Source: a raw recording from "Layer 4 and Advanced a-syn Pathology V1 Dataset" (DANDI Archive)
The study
Alpha-synuclein preformed fibrils, which seed Lewy-like aggregates, were injected into mouse primary visual cortex (V1). Neuronal calcium was imaged there in living mice 3-6 months later (layer 4) or 11-13 months later (advanced pathology).

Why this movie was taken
It is one of many runs collected to follow V1 activity, here a spontaneous run (not a visual stimulation run) 6 months after injection in Scnn1a-Cre:GCaMP8s mouse 1001. The file does not say whether this mouse got fibrils or was a control. Two-photon imaging of GCaMP8s, a calcium indicator mainly in layer 4 excitatory neurons, brighter when they fire; it does not label aggregates. Left: fluorescence, fixed contrast, gamma 0.8. Right: same field, dF/F above each pixel's 30th percentile in this clip, black 0% to white +134%; falls below baseline are not shown, fine speckle is noise and embossed edges are tissue motion. The clip is 0-59.6 s, 150 frames about 0.4 s apart, each averaging 4 raw frames (10 Hz), so faster events are blurred. Rigidly aligned (largest shift 2 px), smoothed; no bleaching correction. Scale not recorded; view may be rotated or mirrored. Not chosen for content; may be uneventful.

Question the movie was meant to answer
Without visual stimulation, which cells, if any, change in brightness, when, how often, and together or separately?

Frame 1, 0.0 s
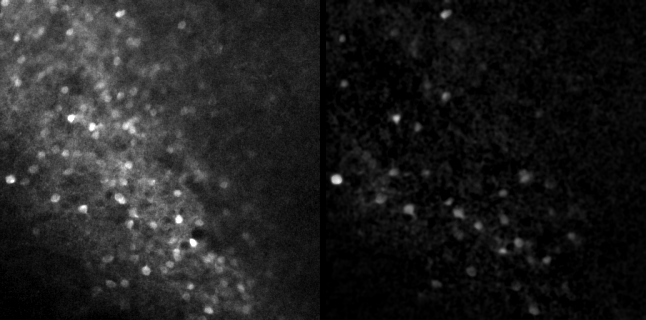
Layer 4 excitatory neurons in V1 are the main cells here, a recurrent network that normally receives visual input from the thalamus and passes it to other layers. When one fires, calcium enters through voltage-gated channels and binds GCaMP8s, which brightens; pumps and exchangers then clear the calcium. The fluorescence therefore reports recent spiking, smoothed by the sensor and the 0.4 s averaging. With no stimulus shown, activity should come from ongoing thalamic and cortical drive, which in other work varies with arousal and movement. Seeded alpha-synuclein might alter that activity, but aggregates are unlabelled and this mouse's treatment is unknown, so one clip cannot test it.

The labelled somata lie in a diagonal band within a glow of neuropil (dendrites and axons), flanked by dimmer tissue, probably because a tilted or curved imaging plane leaves layer 4. A dark gap beside one bright soma is probably a blood vessel.

At this moment the network is sparsely active: a couple of dozen scattered somata sit above their baselines, most only modestly, while one at the band's margin is strongly elevated. Many cells bright in raw fluorescence show little dF/F, so their brightness probably reflects indicator level or resting calcium. The neuropil is nearly flat, arguing against a strong population-wide event now.

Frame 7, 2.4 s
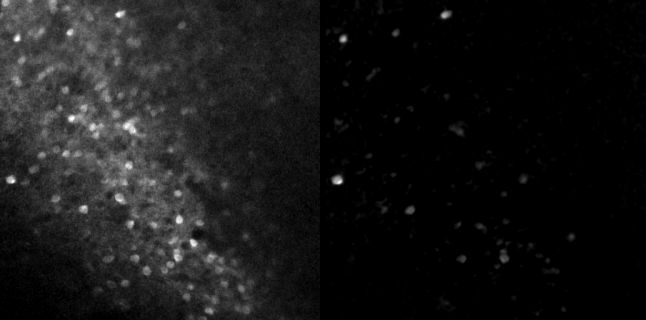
The network passes through a brief, weak shared rise and then quiets, while individual neurons fire on their own schedules. At 0.4 s the whole field brightens slightly, then sinks to around or below baseline by 2.4 s. This adds a shared rise to the nearly flat picture at 0.0 s. Common synaptic input could raise calcium in many dendrites and axons, but from 0.4 to 2.4 s the band and the dim flanking tissue fall by similar fractions, roughly 15%, so a whole-field change such as slight motion or a haemodynamic shift explains the signal at least as well.

Several somata active at the start fade, as expected when spiking stops and calcium is cleared. Others turn on separately: one soma in the lower band peaks at 0.8 s and is nearly gone by 1.6 s, when a near neighbour becomes active. A neuron near the band's upper edge climbs from about 1.2 s and stays elevated. The strongly active cell at the margin dims until 1.6 s, then rebrightens, suggesting a second burst. Somatic activity is therefore mostly staggered.

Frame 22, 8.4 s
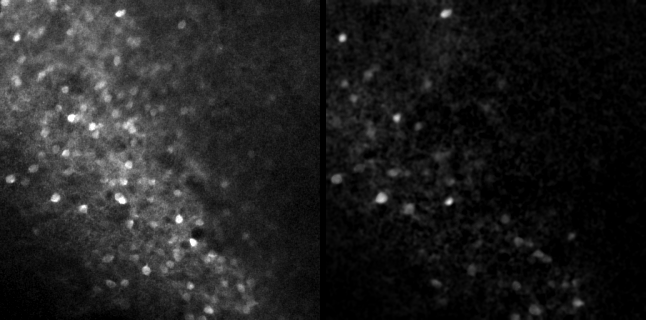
The network dips into a quiet phase around 4.4 s, then becomes progressively more active, still through different neurons at different times. At 3.2 s, one mid-band element brightens with short radiating branches, probably a neuron whose soma and proximal dendrites lie in the plane. It has mostly faded by 4.4 s, consistent with a short burst followed by calcium clearance.

The margin cell dims by 4.4 s, surges again at 5.6 s and declines, so it fires in repeated bursts. Its neighbour inside the band rises as this happens, peaks at 6.4 s, dips and rebrightens by 8.4 s. A small mid-band soma builds from about 5.2 s and is among the brightest cells by 8.4 s, so its spiking probably outpaces calcium clearance. A soma near the probable vessel flares at 7.2 s and is weaker by 8.4 s, while an upper-band cell jumps by 7.2 s and stays high. Two cells near the upper edge remain elevated throughout, suggesting sustained firing.

By 8.4 s the upper-band neuropil also brightens, perhaps from growing shared input, though slight tissue motion could contribute.

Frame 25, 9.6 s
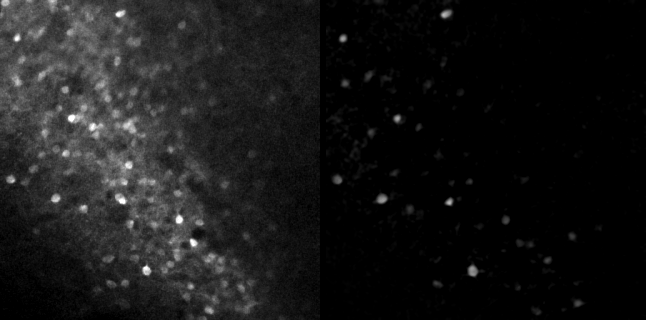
The shared background signal collapses while individual neurons carry on, so the two are largely separable here. A weak diffuse rise persists to 8.8 s, thins by 9.2 s, and at 9.6 s nearly the whole field lies at or below baseline. Fading common synaptic input could quiet the neuropil, but the final drop takes about 0.4 s and includes the dim flanking tissue, so slight axial motion or another whole-field change probably contributes. That weakens the earlier suggestion of growing shared input at 8.4 s.

Against this drop, one lower-band neuron is dim through 9.2 s and then brightens sharply at 9.6 s, best explained by a new burst admitting calcium faster than it is cleared. The soma near the probable vessel rises modestly to 9.2 s and is already falling at 9.6 s, so its activity is brief. The two upper-edge cells and several mid-band somata stay elevated, consistent with continued or repeated spiking, while one cell near the lower margin fades. Firing remains cell-specific rather than synchronous.

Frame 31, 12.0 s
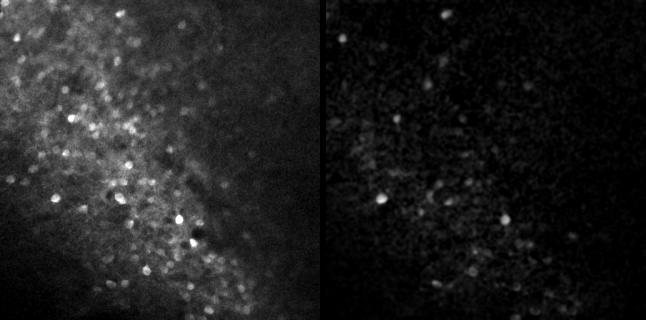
Two neurons start new bursts at nearly the same time while other cells wind down, so some of the firing may be briefly coordinated. The soma inside the band beside the margin cell fades until 10.4 s, then climbs steeply to a peak around 11.6 s. The soma near the probable vessel also weakens, then rises over the same interval and stays high at 12.0 s. They could share an input, but one coincidence cannot distinguish that from chance.

The lower-band neuron that flared at 9.6 s falls within about 1 s, as expected once spiking stops and calcium is cleared, with only a weak partial return from 11.6 s. The margin cell also goes quiet.

A diffuse rise appears at 11.2 s, largely drops at 11.6 s and returns at 12.0 s. The band and the flanking tissue change by similar fractions and the tissue does not shift sideways, so a whole-field change, perhaps slight axial motion, explains the flicker better than synaptic input to layer 4 alone. The two bursting somata stay bright through the drop, so their calcium signals are not simply following the background.

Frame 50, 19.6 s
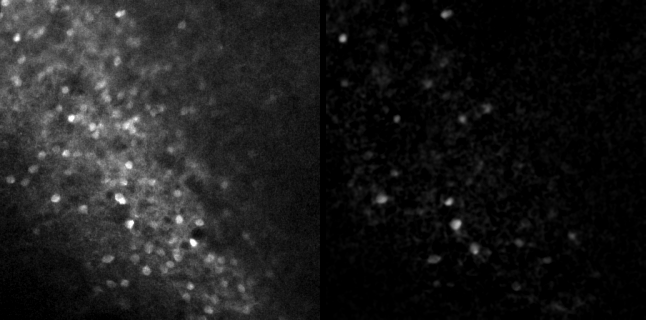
The network keeps passing activity among small sets of neurons. The two cells that rose together before 12.0 s now part ways: the one toward the margin dips to a modest level at 13.2 s just as the one near the probable vessel peaks, then rebounds at 13.6-14.0 s while its partner fades through 14.4 s. It bursts again at 19.2 s. This loosens the case for a lasting common drive, though a shared trigger remains possible. A soma bordering the vessel flares around 13.2 s, and one at the lower margin is active by 14.4 s.

The mid-band neuron already prominent at 8.4 s becomes the strongest, high from about 15 to 18.4 s before dimming by 19.6 s. In mouse brain the sensor's signal halves in about 0.2 s (PMC10060165), so the cell probably kept spiking or burst repeatedly. As it declines, two nearby somata rise; proximity alone does not show that it excited them.

The diffuse rise at 13.2 s again includes the flanking tissue and is gone by 14.4 s, so a whole-field change remains plausible. The two upper-edge cells stay elevated.

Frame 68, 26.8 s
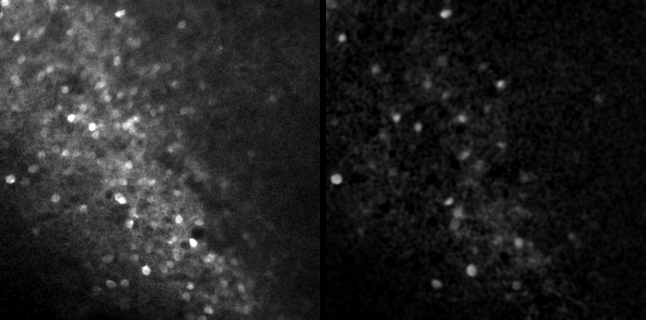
The network goes quiet, then recruits neurons one after another, some of them returning. By 20.8-21.2 s the mid-band neuron that led the previous phase has dimmed to well under half its peak, and nearly the whole field sits at or below baseline, flanking tissue included, so a whole-field change may contribute. That neuron resumes by 22.8 s and stays strong past 26 s, so its pause was brief. A neuron toward the band's outer side stays bright until about 23.6 s, then declines to a weak level by 25.6 s.

A lower-band neuron is silent at 23.2-23.6 s but strongly active at 24.4 s, dips, and rebrightens around 26.0 s, suggesting repeated bursts. The cell near the probable vessel and another at the lower margin strengthen by 25.6 s, while one at the outer margin climbs from about 25.6 s to a high level at 26.8 s. These staggered onsets argue against one synchronous trigger.

One upper-edge cell sinks to less than half its earlier level around 22.8 s and recovers, so its firing rate probably varies. Lower-band neuropil brightens patchily by 26.8 s, perhaps from local synaptic input.

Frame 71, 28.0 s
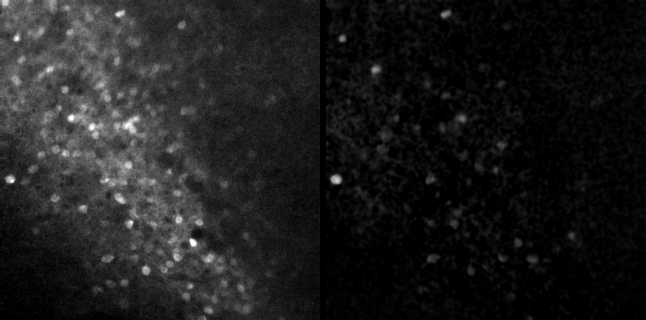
Much of the set that was active at 26.8 s falls silent together over little more than a second, while the tissue shifts sideways. The long-active mid-band neuron, the strong lower-band neuron, its neighbour at the lower margin and a cell on the band's inner side all lose most or much of their signal by 28.0 s. Two upper-band somata begin dimming at 27.2 s and are weak by then. Calcium clearance after spiking stops would produce this decline. The sideways shift at 27.2-28.0 s, the first clear one since the opening second, suggests that the mouse moved. In other mice, brief body movements raise some visual cortical neurons, layer 4 included, and depress others (PMC9512619), but behaviour is not shown here and motion could also dim cells.

Other neurons run against this trend. The outer-margin cell stays strongly elevated, implying continued or repeated spiking, and an upper-band neuron peaks at 27.6 s, as does a mid-band soma. The two upper-edge cells remain active.

The diffuse signal peaks at 27.2 s and then falls along with the flanking tissue, which weakens the earlier suggestion of local synaptic input and makes small somatic changes here uncertain.

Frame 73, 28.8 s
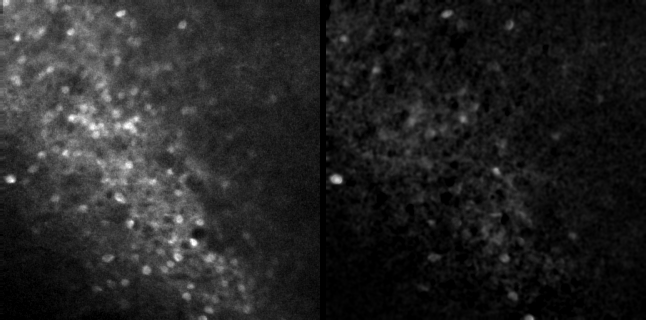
A diffuse signal returns within about 0.4 s while the tissue is still displaced sideways, so it is weak evidence for shared input. At 28.4 s the neuropil is only faintly textured; by 28.8 s it brightens most in two broad patches, mid-band and beside the probable vessel, but the flanking tissue rises by a similar fraction. Shared synaptic input to dendrites and axons could produce the patches; a whole-field or focal change could brighten everything. Several somata appear as dark holes in dF/F. They hardly dim further in raw fluorescence at this moment, so they are probably neurons that have recently stopped firing and stay quiet as their surroundings brighten.

The recent movement still makes single-cell changes less certain. A soma on the band's inner side strengthens across all three frames, so renewed spiking is plausible. Cells in the flanking tissue and at the lower edge appear only at 28.8 s, and may be firing or moving into focus. An upper-band neuron dims, while the outer-margin cell stays strongly elevated, consistent with continued spiking.

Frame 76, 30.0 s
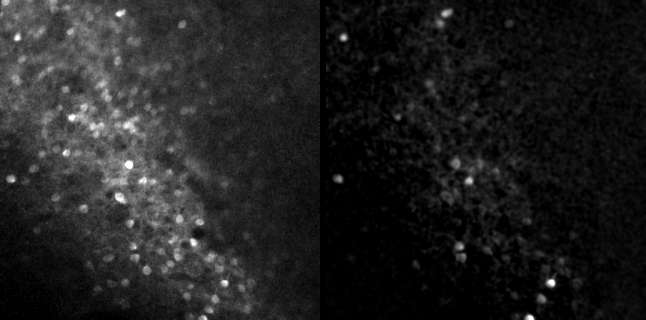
The network recruits a new set of neurons almost together, the first clear joint onset of the clip. Between 29.2 and 30.0 s about ten cells rise, in the lower band, at the lower edge, mid-band and near the upper edge, more than chance alignment of these cells' separate histories would give. Onset comes as the tissue returns from its sideways shift, so movement or a change of arousal may have reset the drive; shared thalamic or recurrent input is another possibility, and none is measured here.

A neuron near the band's lower end is modest at 29.2 s, surges by 29.6 s and stays high at 30.0 s, consistent with a strong burst. A mid-band soma turns on at 29.6 s and persists, while its neighbour strengthens more gradually. Two touching somata in the lower band are faint at 29.6 s and clear at 30.0 s; signal spill between them could contribute. The lower-edge cell seen at 28.8 s is now intense, favouring real firing there.

The outer-margin cell declines through the interval, probably as its spiking tapers off, and the inner-side soma also weakens. The two neuropil patches have broken into fine texture, as a brief input or a focal change could leave.

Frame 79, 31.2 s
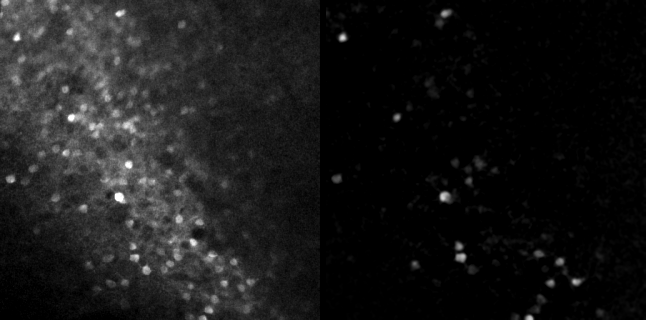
The shared background signal falls away while a mid-band neuron builds up its own activity, again separating single-cell firing from the diffuse component. That soma goes from a faint ring at 30.0 s, where the indicator is probably largely kept out of the nucleus, to the strongest mid-band cell by 31.2 s. GCaMP8s rises in well under 0.4 s, so this stepwise climb suggests spikes adding calcium faster than it is cleared, rather than a slow sensor. It also brightens in raw fluorescence as the neuropil and flanking tissue drop to baseline, so a whole-field change cannot explain it.

The two mid-band somata active at 30.0 s fade gradually, as does the strong lower-end neuron, while two of that neuron's neighbours strengthen. A soma toward the band's outer side also rises. Of the touching pair, the second becomes the brighter by 31.2 s, so signal spill alone is a poor explanation for it. The outer-margin cell dims, then partly recovers; the upper-edge cells stay active.

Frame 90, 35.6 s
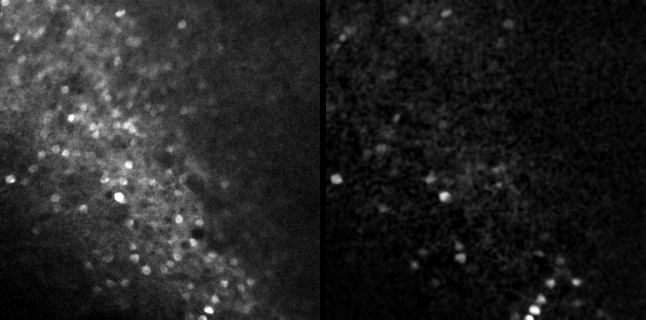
A small cluster of neighbouring neurons at the lower edge is now co-active for seconds, recruited in sequence rather than at one instant. The edge-most cell is already intense at 31.2 s; the uppermost surges at 32.0 s, while the middle one rises at 32.0 s and reaches full strength only by 33.6 s. All three stay high through 34.8 s, with the uppermost weaker by 35.6 s. Calcium from one burst should clear in about a second, so they probably kept spiking. They appear as separate somata in raw fluorescence, making signal spill an incomplete explanation. Stepwise recruitment would fit local recurrent excitation or a spreading shared input, but neither can be tested here.

Elsewhere cells follow their own courses. The outer-margin cell nearly falls silent at 32.8-34.0 s, partly returns by 34.8 s and is strong at 35.6 s. The mid-band neuron drops after 31.2 s but keeps a moderate signal and rebrightens. The two long-active upper-edge cells begin to wane from about 34 s, probably as their firing slows.

At 35.6 s a diffuse rise reaches the flanking tissue, so a whole-field change probably contributes to it.

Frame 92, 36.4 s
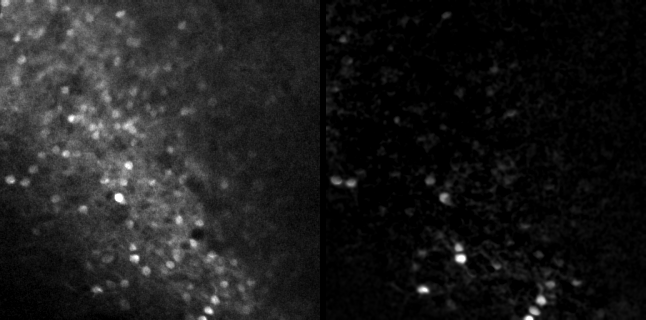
The network changes its cast again: fresh bursts start in several places as the longest-active cells fade. The two upper-edge neurons and a bright upper-band neuron, active for most of the preceding half minute, sink together from moderate to weak signals by 36.4 s. The diffuse rise fades over the same frames, even in the flanking tissue, but the drop in these cells is much larger, so reduced spiking is likely.

A lower-margin neuron and one beside the outer-margin cell both turn on at 36.0 s and strengthen by 36.4 s, also in raw fluorescence. They lie far apart, so a common input is possible, but so is chance. Two adjacent lower-band somata hold a modest signal and then rise together at 36.4 s, one of them steeply. Fine threads around them could be active neurites, but the tissue shifts sideways again at 36.4 s and would leave similar edges.

The outer-margin cell and the strong mid-band neuron dim, probably as spiking slows. The lower-edge cluster loosens: its middle cell weakens while the uppermost rebrightens, suggesting that each neuron sets its own firing after the cluster forms.

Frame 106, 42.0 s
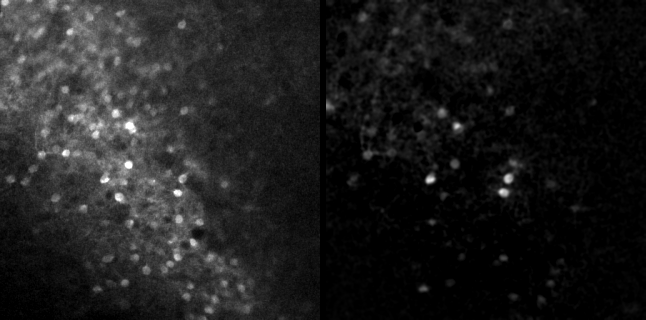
The network replaces a lower-band set of active neurons with a mid-band one. The stronger lower-band neuron stays intense to 39.6 s, outlasting its partner, so it probably kept spiking for about 3 s; it is nearly silent by 42.0 s. The lower-edge cluster winds down after 37.2 s, ending its long co-activation, and the two upper-edge neurons active for the first half minute are now near baseline.

Meanwhile one mid-band soma builds from 37.2 s, two more, one of them nearer the vessel side, turn on by 37.6 s, and another higher up follows at 39.2-40.0 s. From 40.4 to 41.2 s nearly everything dims, even the flanking tissue, so a whole-field change probably masks some firing; the lower-band cells do not recover from it. Between 41.6 and 42.0 s a different group rises close together: two adjacent somata beside the vessel-side cell, the first mid-band soma again, and others above. They brighten in raw fluorescence too, and most were visible as dim somata before, so new firing explains them better than cells merely moving into focus. Shared input or local excitation could link them, but neither can be tested here.

Fine neurites emerge with the upper-band glow at 42.0 s, so a focal shift may contribute to that diffuse rise.

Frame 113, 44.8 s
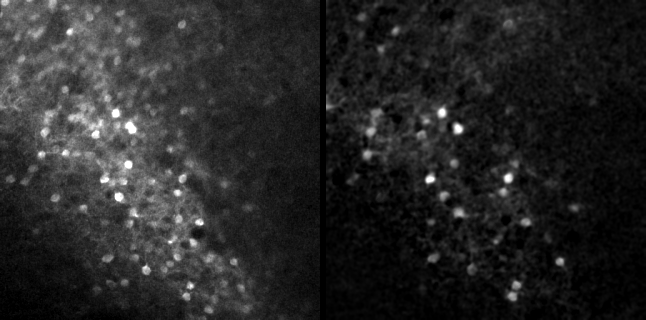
The network gains active neurons in two steps and holds them. Three mid-band somata stay strong throughout, one of them building until about 43.2 s. As GCaMP8s signals normally fade within about a second, these cells probably kept spiking or burst repeatedly. The adjacent pair that rose together before 42.0 s now separates: one dims from 43.6 s, while the other dips and recovers by 44.8 s, so joint onset did not bind their later firing. A neuron at the band's margin follows its own course, climbing to a peak at 44.0 s and fading by 44.8 s.

At 44.4-44.8 s several more somata brighten together, in the outer band, mid-band and lower band. Part of this rides on a diffuse rise of similar fractional size in band and flanking tissue, so the number is uncertain, but the strongest cells rise well beyond their surroundings. Few cells dim at the same time, whereas a pure change of focus should lose some cells as it gains others. Widespread recruitment by shared input, or a change in brain state, is therefore likely, though a small focal shift may add to it.

A mid-band neuropil patch appears at 44.0 s before the flanking tissue brightens much and becomes the brightest part of the glow, which fits local synaptic or dendritic activity.

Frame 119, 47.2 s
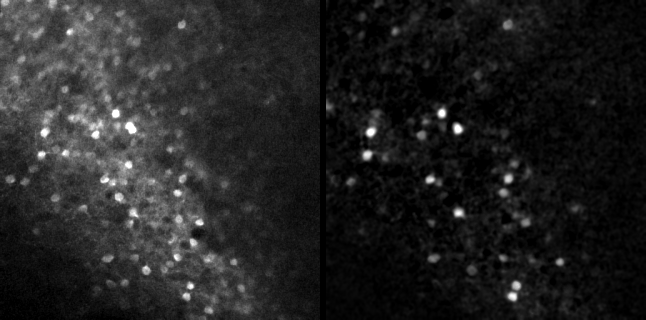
The network now holds its largest active set so far, about twice as many clearly elevated neurons as in the first 40 s, while the shared signal drains away. Two neighbouring somata at the band's outer side ramp up, the upper one reaching a high level by about 45.6 s and the lower rising more modestly. Both hold through 47.2 s and are brighter in raw fluorescence too, so they probably keep spiking. Neuropil just inside them glows at 45.2-46.0 s, then thins over about a second. That gradual, local fade resembles waning synaptic or dendritic activity more than a sudden focal shift, and the glow could reflect input to the pair. The two somata outlast it, though, so ongoing drive or recurrent excitation may sustain them.

Other neurons follow separate courses. A mid-band soma strengthens by 45.6 s while its dimmer neighbour fades almost to background, and a neuron toward the vessel side weakens later. An isolated cell in the flanking tissue, weakly active before, surges at 46.4 s as its surroundings darken, favouring real firing. Two upper mid-band cells stay at the top of the display range, so they clearly remain active but their variations are hidden.

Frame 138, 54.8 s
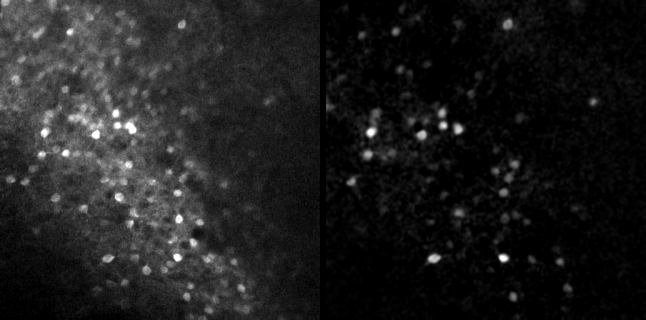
The network keeps most of its enlarged active set while individual cells trade strength over seconds. Of the two strong upper mid-band cells, the higher dims by 49.6 s, while the other holds through 51.2 s before weakening. A soma between them climbs from a weak signal at 49.6 s to a strong one by 54.8 s, in raw fluorescence too. Spill from its neighbours should have fallen as they dimmed, so its own spiking is more likely; shared local input is possible.

The outer-side pair separates: the upper cell dips at 49.6-50.0 s, then stays intense, while the lower fades and partly returns by 54.8 s. Ongoing common drive therefore cannot alone explain both.

In the lower band, one margin neuron is sustained from 49.6 s and strong at the end. Another is strong at 49.6-52.4 s before waning, and a third peaks twice, at 50.4 and 54.8 s, suggesting separate bursts. The lower-edge pair and two mid-band cells decline. A faint glow near the outer pair at 52.4 s soon thins, perhaps brief synaptic input, though motion is possible. The persistence of most members suggests that the drive to this set continues, rather than each cell firing in turn.

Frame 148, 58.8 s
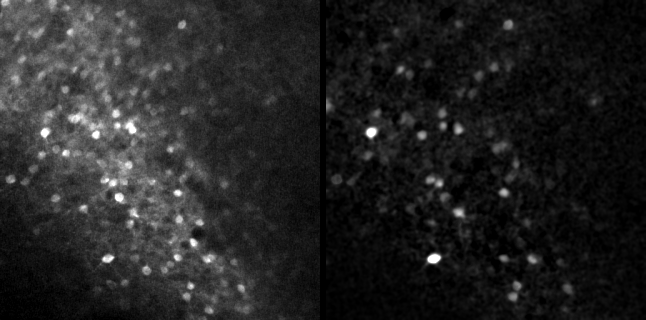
The network keeps its active set, but its members still fire in separate bursts. The lower-band margin neuron dims until 56.8 s, then surges by 57.6 s along with a short process, probably a proximal dendrite into which calcium also rises with spiking. It stays intense through 58.8 s, so firing must have resumed and continued. The upper cell of the outer-side pair dips and recovers over the same interval; common input could time both, though one coincidence proves nothing.

A mid-band soma, weak at 55.6 s, flares with radiating branches at 56.0 s and has mostly faded by 57.6 s. This fast rise and slower decay fit a single short burst followed by calcium clearance, unlike the persistent firers. In the upper mid-band group one cell strengthens to a peak near 56.0 s before fading, while its neighbours drift down, so the group does not act as a unit. The lower-band neuron that peaked at 54.8 s declines as that neuron's neighbour turns on from about 55.2 s.

An adjacent mid-band pair brightens together by 58.8 s, also in raw fluorescence. The diffuse rise then includes flanking tissue, so a whole-field change may contribute to fainter signals.

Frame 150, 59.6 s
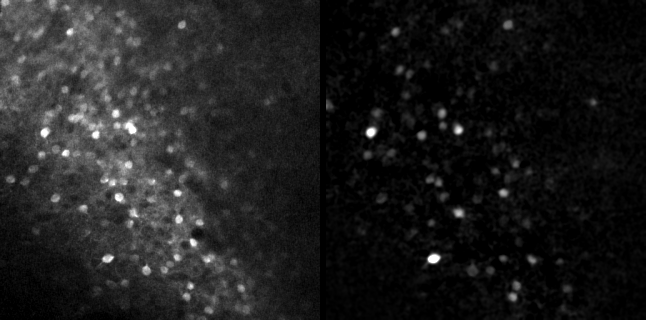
The network ends the clip with several neurons still firing persistently while the shared signal drains away. From 58.8 to 59.6 s the diffuse rise fades in the band and the flanking tissue, as either a focal shift or waning input could produce. The lower-band margin neuron and the upper cell of the outer-side pair stay intense, so they probably keep spiking. In the upper mid-band, one soma strengthens steadily while a close neighbour fades; this partly reverses the group's decline and shows its cells still diverging.

An upper-band neuron climbs from a weak to a clear signal, in raw fluorescence too, despite its darkening surroundings, favouring a new burst. The adjacent mid-band pair dims with the background, so its joint rise was brief and perhaps partly motion.

Over the minute, single cells follow their own time courses, but the active set also changed in steps, most clearly at 29-30 s and between 42 and 45 s, after which more cells stayed active. No burst involved most of the labelled neurons at once.

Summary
Layer 4 excitatory neurons integrate thalamic and recurrent cortical input. Spikes admit calcium, which brightens GCaMP8s until pumps and exchangers clear it. Without visual stimulation, this V1 network stayed active through small sets of neurons, and the sets changed partly in steps. To about 27 s, scattered cells took turns around a few persistent ones: two upper-edge cells stayed elevated, a margin cell surged again at 5.6 s, a lower-band neuron burst at 9.6 s, and a mid-band neuron was strong from about 15 to 18.4 s and again from 22.8 s. At 27-28 s the tissue shifted sideways and much of this set went quiet; at 29.2-30.0 s about ten other cells rose almost together. Three neighbours at the lower edge, recruited in sequence, were co-active to 34.8 s. The upper-edge cells faded near 36 s, the lower band by 42.0 s, and new mid-band cells rose at 41.6-42.0 and 44.4-44.8 s. About twice as many cells were then active, and most stayed so to 59.6 s. Diffuse signals usually changed the band and the flanking tissue by similar fractions, so most of the flicker is better explained by whole-field changes than by layer 4 synaptic input alone.

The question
The movie answers this partly. Many labelled neurons brighten, each with its own time course. Some burst for about a second (9.6 s; 56.0 s), others stay elevated for several seconds, and the two upper-edge cells stayed elevated for most of the first 34 s. They also change together: the joint onset at 29.2-30.0 s exceeds what shifting each cell's trace at random produces, and further groups rose at 42-45 s, where the count depends on how background is removed. Of 126 traced sites, about 10 were clearly elevated at a time before 28 s and 22 to 26 after 45 s; never more than about a quarter at once, so there was no burst of the whole population. Spike rates and synchrony finer than 0.4 s remain unresolved, and the brightest cells reach the display limit. The clip cannot show any effect of alpha-synuclein.

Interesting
1. The active set changed in steps. Only one of 11 sites elevated on average over the first 27 s remained so after 50 s, while 29 of 35 persisted from 44-50 s onward. The tissue shifted sideways at 27-29 and 36-39 s, so movement may have changed the network's state; in other mice, fidgets excite some visual cortical neurons and depress others across layers (PMC9512619). Most switching cells were visible with the same outline before and after, and the quiet tissue changed little, which favours firing over a change of focus, though small axial drift remains possible. Confidence is high that the set changed, moderate that it was neural, low on cause. A static red marker, volumetric imaging and pupil and running records would help.

2. Neurons showed both short bursts and seconds-long elevations, although the sensor's signal halves in about 0.2 s in mouse brain (PMC10060165). The long ones could reflect sustained drive, recurrent excitation or slowed calcium clearance. Confidence is high that both exist, low on mechanism. Simultaneous cell-attached recording would separate spiking from clearance; comparing fibril-injected with control mice would test for a link to pathology.

3. The lower-edge trio's stepwise co-activation could reflect spreading shared input or local connections. Confidence is moderate that it is neural, low on cause. Longer, neuropil-corrected recordings tested against time-shuffled traces, then single-cell holographic stimulation, could distinguish these from chance.

